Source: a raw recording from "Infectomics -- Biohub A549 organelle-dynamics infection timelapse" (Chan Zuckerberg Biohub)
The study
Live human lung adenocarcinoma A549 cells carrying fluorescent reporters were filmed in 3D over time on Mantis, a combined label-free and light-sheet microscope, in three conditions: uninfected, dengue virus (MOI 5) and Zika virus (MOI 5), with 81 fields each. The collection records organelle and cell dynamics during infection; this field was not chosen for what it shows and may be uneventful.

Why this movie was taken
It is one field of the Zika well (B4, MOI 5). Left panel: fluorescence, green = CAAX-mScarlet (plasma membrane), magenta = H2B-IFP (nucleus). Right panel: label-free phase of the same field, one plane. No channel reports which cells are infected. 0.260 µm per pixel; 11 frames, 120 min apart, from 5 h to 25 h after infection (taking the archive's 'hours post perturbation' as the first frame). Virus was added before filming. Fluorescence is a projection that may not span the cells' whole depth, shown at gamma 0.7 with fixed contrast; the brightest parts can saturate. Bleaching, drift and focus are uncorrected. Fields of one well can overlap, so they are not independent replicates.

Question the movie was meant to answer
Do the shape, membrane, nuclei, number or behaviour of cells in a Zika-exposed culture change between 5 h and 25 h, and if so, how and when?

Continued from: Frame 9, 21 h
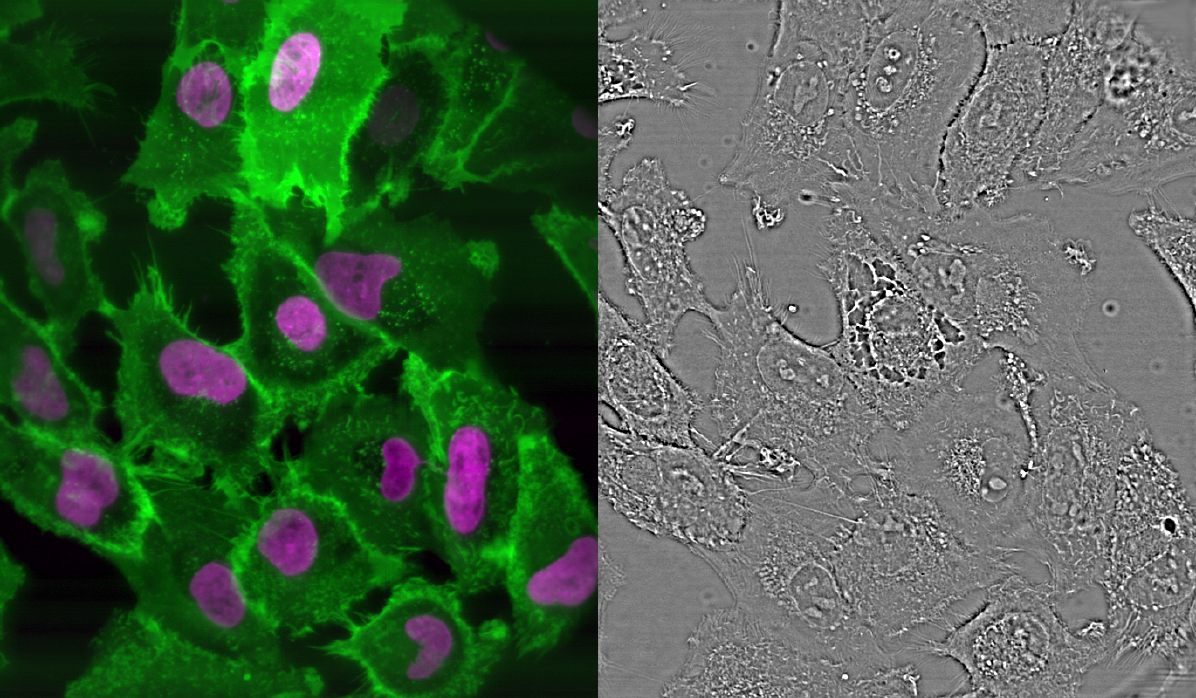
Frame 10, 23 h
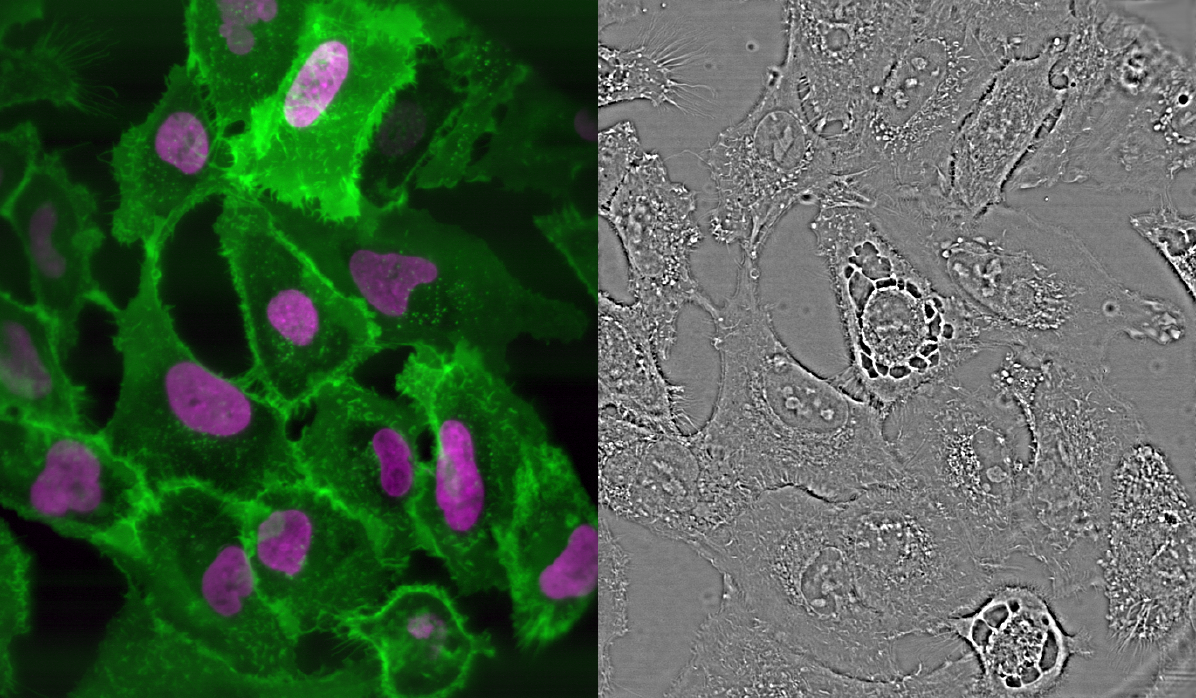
The vacuolation is now advancing in two cells, which strengthens the case for a cytopathic effect. In the upper pair's right-hand cell, the angular clefts have swollen and merged into a ring of rounded compartments around the nucleus. They still lack CAAX rims, and the nucleus stays smooth and oval, so this fits dilating ER better than endocytic vacuoles or apoptosis. In other work, Zika causes similar paraptosis-like vacuolation (PMC6971992, PMC7508361), but other ER stress remains possible. A cell cut by the right edge also shows dark clefts, too little of it to judge.

The compact lower cell has changed faster. In two hours large vacuoles have filled its periphery, its body has rounded behind a bright CAAX margin, and its crescent nucleus has become a small, faint H2B mass with about a third of its former signal. Nuclear collapse is possible, but the rounding cell more likely carried chromatin out of the projected depth, as in the upper cell at 19 h. Its earlier compaction now looks more like stress than mitotic entry.

Most neighbours look healthy and motile: the upper pair's left cell has extended a long arm to the cell above, enclosing a gap. The second pair's nuclei remain joined by a faint, shorter H2B strand, so their bridge persists.

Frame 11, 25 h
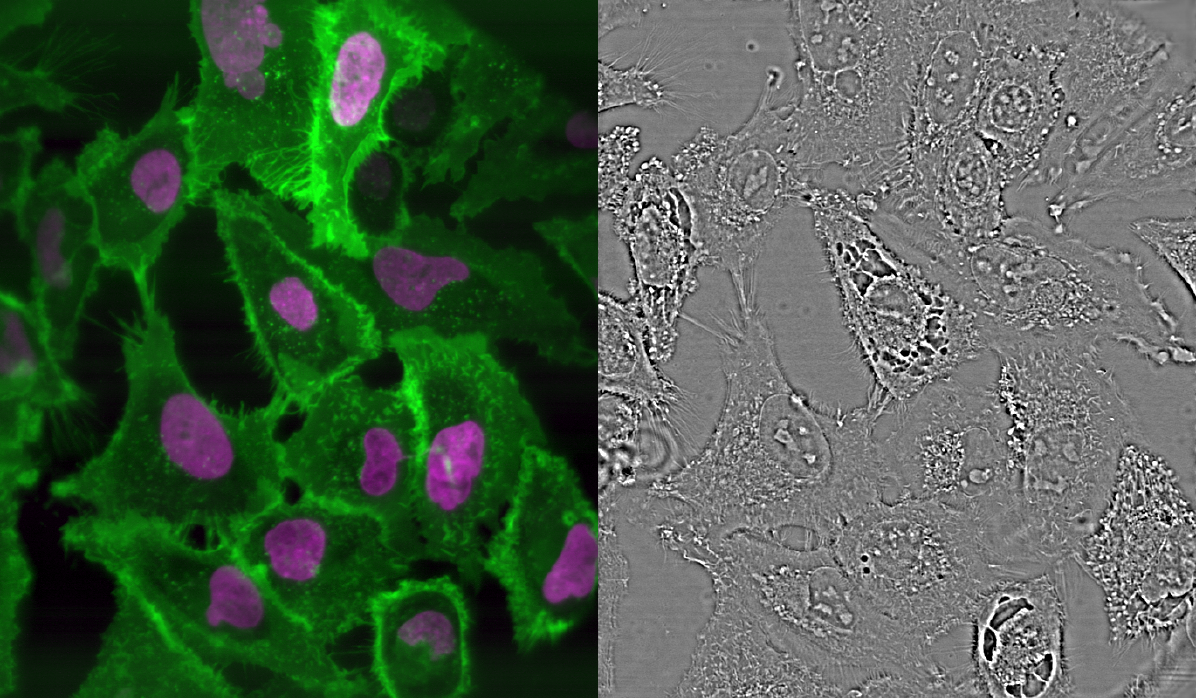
Vacuolation has probably reached a third cell. The cell near the left edge, granular at 23 h, now has dark clefts flanking its nucleus in phase, resembling the upper pair's right-hand cell at an earlier stage. This staggered onset fits asynchronous infection, but infection remains unproven and shared stress could do the same.

That right-hand cell's rounded compartments have become irregular clefts reaching toward its tip. It has narrowed, and its nucleus, slightly smaller, remains uncondensed. In the compact lower cell, vacuoles are fewer and larger, probably by fusion; its H2B has returned as a broad dome, so the 23 h loss was mainly a projection effect, and it remains attached.

Division has not stopped. At the upper right, one dim interphase nucleus has been replaced by two, each about two thirds its area and together carrying similar H2B, in two small cells filling the old footprint: a probable third division.

The original central cell has left its place by the left edge; retraction fibres lie there beside an out-of-focus rounded body, so departure and rounding cannot be separated. The left cell's long arm has thinned to a tether, and a multi-budded nucleus like that of 5 h has re-entered at the upper edge. The second pair's chromatin bridge persists. By 25 h, vacuolation is the clearest late change, without confirmed death.

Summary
A549 cells hold a loose epithelial sheet by balancing adhesion, actin-driven protrusion and actomyosin contraction. At 5 h they were well spread, and one was in mitosis. Two cells rounded (5 h and 9 h) and were each replaced within two hours by a daughter pair; retraction fibres marking the old footprint probably guided respreading. A third cell probably divided between 23 and 25 h. The first two divisions left H2B strands between sister nuclei: a faint one lost by 21 h, and one visible in every frame from 11 to 25 h. Throughout, cells exchanged neighbours, making ruffled seams, then withdrawing and leaving fibres or tethers. Several nuclei notched and recovered, probably under mechanical strain. Dark vacuole-like bodies lying on a cell border at 13 h had gone by 15 h.

Late change came cell by cell. At 19 h the right-hand cell of the upper pair developed perinuclear dark bodies, which became a network of clefts by 21 h and swollen compartments by 23 h. A compact lower cell had vacuolated heavily by 23 h, and a left-edge cell probably followed by 25 h. These vacuoles lacked clear CAAX rims, fitting dilated ER. All three cells remained attached with uncondensed chromatin; brief losses of H2B signal in two of them were probably depth effects. No death was confirmed.

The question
The movie answers partly. Behaviour and shape changed throughout, but mostly as ordinary migration, division and contact exchange. The distinctive late change is cytoplasmic vacuolation in two clear cells and one probable cell, from 19 to 25 h; the 21 h and 23 h frames show it best against the 5 h and 11 h frames. Three uninfected fields over the same hours showed no comparable growing ring of perinuclear clefts, whereas another field of the Zika well had rounded cells with fragmented H2B from 19 h. Uninfected fields did show lobed nuclei, chromatin bridges and, in one, a dying-looking body at 25 h, so those are not viral signs. Nuclei changed without lasting condensation, and most plasma membranes looked intact. Cell number cannot be judged, because cells cross the field edges. ER-derived vacuolation is a known Zika effect (PMC6971992), but with no infection marker and few fields, causation remains unproven.

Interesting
First, vacuolation occurs in scattered cells beside unaffected, motile neighbours, while nuclei stay uncondensed. This could reflect asynchronous infection and paraptosis-like ER swelling. I am confident of the vacuoles, moderately of an ER origin, and less of a viral cause. An ER-lumen reporter, NS3 or envelope staining after filming, and counts over all mock and Zika fields would test it.

Second, the second daughter pair stays joined by a chromatin bridge for at least 14 h, about 4 to 8 µm long when resolved, and its larger nucleus carries roughly three times the H2B signal of the smaller. In other work such bridges last 3 to 20 h (PMC10131833). I am confident of the bridge, less of the imbalance, since projection depth affects it. Similar bridges in uninfected fields point to the cell line's chromosomal instability. Full z-stacks, faster imaging and lamin or BAF labelling would show how it forms and ends.

Third, nuclei notch and kink beside contractile edges, then become smooth, as between 11 and 13 h. Actomyosin strain probably deforms them; I am fairly sure of the reversibility, less of the mechanism. Live actin imaging with mild myosin inhibition, in infected and mock cultures, would separate strain from viral remodelling.

